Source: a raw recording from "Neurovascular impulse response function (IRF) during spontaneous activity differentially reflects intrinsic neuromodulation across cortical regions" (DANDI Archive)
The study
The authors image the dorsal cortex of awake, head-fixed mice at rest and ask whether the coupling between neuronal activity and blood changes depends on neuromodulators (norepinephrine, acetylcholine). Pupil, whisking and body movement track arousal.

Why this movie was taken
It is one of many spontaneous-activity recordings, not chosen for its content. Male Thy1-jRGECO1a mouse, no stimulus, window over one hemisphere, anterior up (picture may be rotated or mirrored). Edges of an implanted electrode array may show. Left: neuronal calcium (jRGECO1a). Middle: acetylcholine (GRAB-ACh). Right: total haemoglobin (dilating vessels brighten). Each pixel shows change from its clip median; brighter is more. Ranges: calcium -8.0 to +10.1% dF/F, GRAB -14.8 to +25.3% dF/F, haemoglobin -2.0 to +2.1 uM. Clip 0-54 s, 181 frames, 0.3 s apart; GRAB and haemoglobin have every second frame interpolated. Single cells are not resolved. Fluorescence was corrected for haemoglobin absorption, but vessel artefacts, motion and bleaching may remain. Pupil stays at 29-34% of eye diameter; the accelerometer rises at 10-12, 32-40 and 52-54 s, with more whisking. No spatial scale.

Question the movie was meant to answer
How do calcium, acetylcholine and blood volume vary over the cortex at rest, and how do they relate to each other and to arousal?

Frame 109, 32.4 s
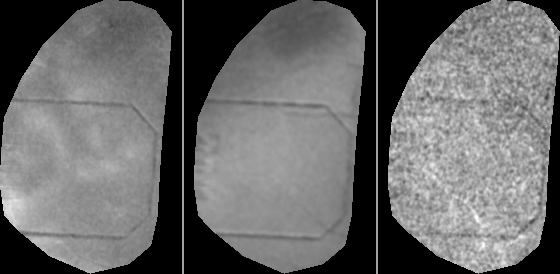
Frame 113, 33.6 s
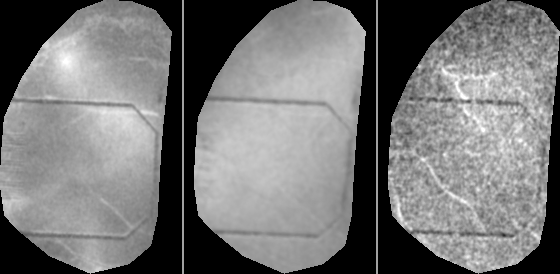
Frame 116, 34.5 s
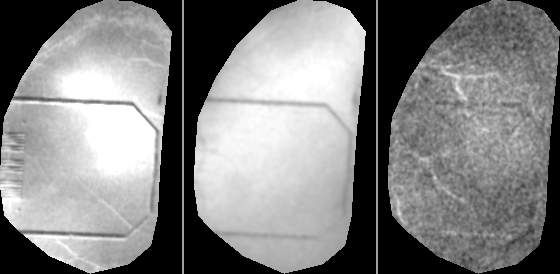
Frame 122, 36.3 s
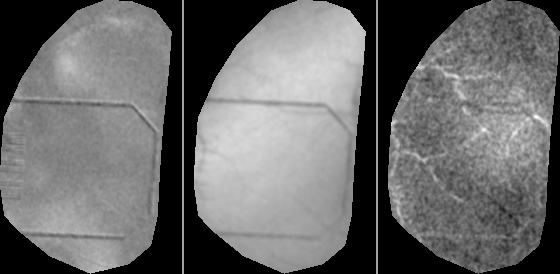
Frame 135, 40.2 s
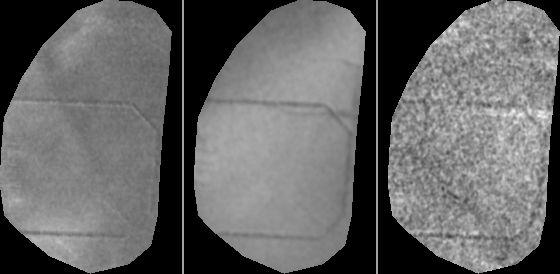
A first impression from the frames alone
Medial-central cortex dilates after the strongest burst but anterolateral cortex barely does. Seen: at 34.5 s both groups exceed the calcium display range. At 35.4-36.3 s raised haemoglobin is concentrated in medial-central tissue and the branches there, while frontal and posterior tissue stays near median. Inference: neurovascular gain differs by region during high arousal, through vascular supply, interneuron recruitment or noradrenergic constriction. Anterolateral firing was somewhat weaker, and the earlier medial firing may have summed.

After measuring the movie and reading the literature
Blood volume roughly follows local neural activity
After one strong burst in a resting mouse, blood volume rose in both of the most active patches of cortex, about 20-35% less in the anterolateral one, but these two clips of one mouse cannot show whether its blood vessels truly respond less.

Tests that could not be run come first: unclipped calcium, matched bursts in other mice, norepinephrine imaging, and a window without the array. The regional-gain idea needs all of them.

During movement at 32-40 s this mouse shows a large acetylcholine rise and a burst in two calcium patches, one medial-central and one anterolateral. The first reader saw the subsequent blood-volume rise concentrate medially and inferred regional differences in neurovascular gain.

The medial concentration is real in this one event. Medial total haemoglobin is 1.33-1.39 uM while frontal and posterior cortex is slightly below its median; no frame outside the event matches the regional difference. But the anterolateral patch does dilate, to 0.74-0.94 uM, about 70-80% of the medial rise over unresponsive cortex. Earlier medial firing is not supported.

Blood volume broadly follows local calcium: this holds in 6 of 6 movies against time-shift nulls, and is expected. Coupling is not uniform, since posterior calcium of 4-7% in this event produced no rise.

Whether anterolateral gain is lower is unresolved. Over nine activity windows in two clips of this mouse, haemoglobin is lower anterolaterally in seven. Per unit local calcium it is lower in six, and in three once calcium is blurred by 12 pixels. The paired gain ratio includes 1 in this clip (0.93, 0.65-1.07) but lies below 1 in the second (0.82, 0.56-0.85), which speaks against equal gain. Patch size explains part of the event: the best independent blur, a flat optimum at 6-20 pixels, predicts a ratio of about 0.73-0.95 against 0.70 observed.

Arousal dependence is suggestive at most. Per-calcium response is below 1 in four of four high-acetylcholine windows and two of five others, but after 12-pixel blur in only one of four high windows. Acetylcholine improves the difference model in the second clip (R2 0.51 to 0.63), less than summed calcium does (0.68), and not at all in this clip.

The display could contribute: calcium is clipped in both patches for two frames, zero is each pixel's clip median, and only the medial patch lies under the array. Motion is unlikely. Mechanism is entirely untested.

The dataset's record already names regional, arousal-dependent coupling as its subject, and an opened review describes regional blood-flow differences during movement. I favour ordinary local coupling with spatial and technical contributions (about 55%), with a modest standing gain difference in this mouse as the main alternative (about 25%).

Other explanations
1. A modest, standing lower gain at the anterolateral site of this mouse, biological or optical: about 0.25. For: second-clip gain ratio 0.82 [0.56-0.85]; HbT per calcium lower in 6 of 9 windows. Against: this clip's interval includes 1, and with 12-px blur only 3 of 9 windows are lower. The medial patch lies under the array outline and the anterolateral one outside it, so optics could produce it (inference).

2. Arousal-dependent loss of anterolateral gain: about 0.12. For: HbT per calcium is below 1 in 4 of 4 windows with high acetylcholine (0.64, 0.89, 0.95, 0.93) and in 2 of 5 with lower acetylcholine (0.75, 0.57; others 1.09, 1.03, 1.28). In the second clip, adding acetylcholine raises the difference-model R2 from 0.51 to 0.63. Against: summed calcium raises it more, to 0.68; in this clip acetylcholine adds nothing (0.20 to 0.20); with 12-px blur only 1 of 4 high windows is below 1 (0.70, 1.00, 1.02, 1.04); the lowest ratio of all (0.57) is at moderate acetylcholine. Norepinephrine was not imaged and the pupil does not rise.

3. Clipping hiding a larger medial calcium peak: a contributor. For: both ROIs are fully clipped in frames 116-117. Against: frames 115 and 118 differ little (9.1 vs 9.1; 8.1 vs 7.0).

4. Motion: about 0.05. The HbT array-edge signal follows mean HbT (r = -0.85) and the regional difference weakly (r = 0.29). Branches and diffuse tissue brighten, without the paired edges of displacement.

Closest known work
PMC8802326 (passages opened), nearest for regional difference: a review stating that movement raises neural activity with increased blood flow in some areas and decreased flow in others, with a figure contrasting forelimb/hindlimb and frontal cortex. Same: blood-volume change during movement differs by region. Different: locomotion averages and electrophysiology; here one spontaneous event and a partial shortfall anterolaterally. 
PMC11177117 (passages opened), nearest for method and local coupling: jRGECO1a, GRAB-ACh and haemoglobin widefield imaging, showing whisker-evoked activation and functional hyperaemia. Different: no regional-gain comparison in the passages read. 
PMC4922613 (passages opened): local and global, pupil-linked haemodynamics in mouse visual cortex. Different: visual stimuli, no calcium. 
PMC7556878 (passages opened): discusses neural-vascular mismatches and cites Huo, Smith and Drew 2014, which was not found or opened. 
PMC5206542 (not available) and PMC13249851 (no match inside) gave nothing usable.
Left as new: at most an unproven 20-35% shortfall at one site in one mouse.

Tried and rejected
My first claim that the gains simply overlap was too strong: a paired gain-ratio bootstrap puts the second clip below 1. The claim that a 12-20 px spread explains the event was also too strong: the independently fitted optimum is flat and lies at 6-20 px. Gamma-kernel fits with a global HbT regressor gave near-zero, poorly determined frontal and posterior gains, so were not used. A contrast fit outside the event gives a gain of 0.10 against 0.22-0.25 in the event, so the linear model fails in amplitude. Background-subtracted HbT ratios are 0.57-0.76 in all five second-clip windows and 1.79, 1.19, 0.74, 0.58 in this clip; they are not divided by calcium. Sweeping ROI centre and size kept anterolateral HbT at 0.63-1.04 and medial at 1.06-1.48 uM. Pixel-wise gain maps show no consistent low anterolateral zone, but regions are not registered.

Display effects: clipping does affect calcium amplitude. Median subtraction sets each pixel's zero, so the slightly negative frontal/posterior values are relative only. Interpolated HbT frames were excluded from the map tests and the spatial-blur fit but kept in the time-course fits. The 54 s excerpt leaves few independent bursts.

